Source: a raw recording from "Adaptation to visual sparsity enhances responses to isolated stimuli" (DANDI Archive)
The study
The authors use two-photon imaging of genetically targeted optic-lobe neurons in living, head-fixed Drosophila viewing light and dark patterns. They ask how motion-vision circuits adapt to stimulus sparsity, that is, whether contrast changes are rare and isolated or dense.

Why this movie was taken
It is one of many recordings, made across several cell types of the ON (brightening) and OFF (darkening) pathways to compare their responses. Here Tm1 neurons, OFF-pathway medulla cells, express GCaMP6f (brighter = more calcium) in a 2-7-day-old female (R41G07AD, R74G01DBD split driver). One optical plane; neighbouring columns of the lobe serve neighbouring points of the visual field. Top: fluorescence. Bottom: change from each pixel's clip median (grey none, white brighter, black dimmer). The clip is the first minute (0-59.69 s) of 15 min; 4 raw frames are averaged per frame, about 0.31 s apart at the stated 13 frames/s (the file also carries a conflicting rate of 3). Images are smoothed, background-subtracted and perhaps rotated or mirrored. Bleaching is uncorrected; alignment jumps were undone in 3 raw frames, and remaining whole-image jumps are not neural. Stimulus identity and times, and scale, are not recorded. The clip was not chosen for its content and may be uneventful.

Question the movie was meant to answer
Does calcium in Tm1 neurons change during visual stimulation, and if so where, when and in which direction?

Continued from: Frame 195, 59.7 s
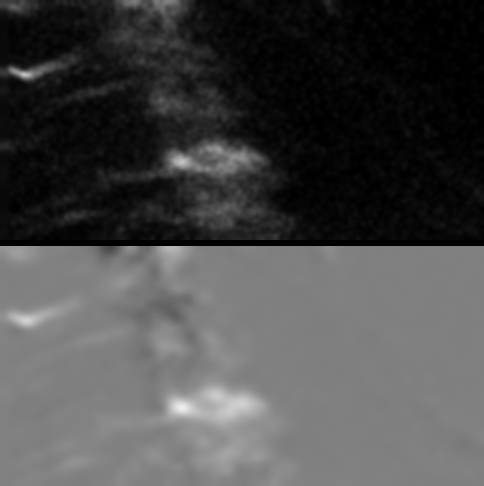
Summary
Tm1 cells relay local darkening, mainly from L2, to T5 motion-sensing cells. Each arbor serves one point of visual space, and GCaMP6f follows its calcium. The imaged arbors, probably lobula terminals, started near rest at 0.0 s. From about 5 to 18 s they rose and fell almost together in seven regular pulses, 2.05 s apart, with small differences between neighbours (12.3 s).

The pulses then stopped, and responses became rare and separated by silence (19-21.5 s, 33-38 s) at about half the median. A broad response came at 22 s. From 27.4 to 28.3 s activity crossed the layer from the edge to the far end; it crossed the opposite way at 38.5-39.4 s and 47.1-47.7 s, and edge-first again at 56.3-56.6 s. Each crossing took about 0.3-0.9 s and was followed by a second response. The last of these ended with the middle arbor dominating, still bright at 59.7 s. Dark edges or bars crossing the visual field probably drove the sweeps. Calcium fell within one to a few seconds, but depth shifts make amplitudes and decay times unreliable.

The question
Yes, Tm1 calcium clearly changes, almost entirely as transient rises in arbors and their neurites. Early rises involve the whole layer at once; later ones are ordered or local: at 27.7 s the edge and pair are active while the far end is not, and at 59.7 s the middle arbor dominates. Movement alone cannot easily explain opposite changes in neighbours (12.3, 28.3, 39.4, 56.6 s). Levels below median return to the same floor as at 0.0 s and are probably rest; no suppression below it is evident. A second fly's Tm1 cells, in a recording of the same length, show the same pulses, silences and sweep directions at nearly the same times, whereas a recording of another length does not. The stimulus therefore probably sets the timing, but its content is unrecorded, so the movie cannot show that darkening caused the rises, or measure adaptation.

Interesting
1. Activity goes from dense, layer-wide pulses to rare sweeps in both directions. This could be a dense then a sparse stimulus, with moving dark edges mapped onto the layer. I am sure of the rhythm and fairly sure of the sweep order, less of the cause. Aligning responses to stimulus times and mapping each arbor's receptive field would test it.

2. Second responses differ by column: after 39 s they are weaker in the pair and far end but not at the edge, and at 58.8 s the middle arbor matches its 56.6 s peak while the far end does not. In the second fly they are faint at 40 and 49 s. Adaptation may differ by column, or the stimuli may. Confidence is low. Paired identical dark flashes at varied intervals, with a calcium-insensitive red marker to correct for movement, would test it.

3. Some neurites brighten before their arbors (27.7, 47.4 s), others after (39.1, 56.6 s). Thin axons may show calcium sooner, or may belong to arbors other than the nearest, or drift into plane. Confidence is low. Fast volume imaging of single labelled Tm1 cells, with voltage and calcium indicators, would separate these.

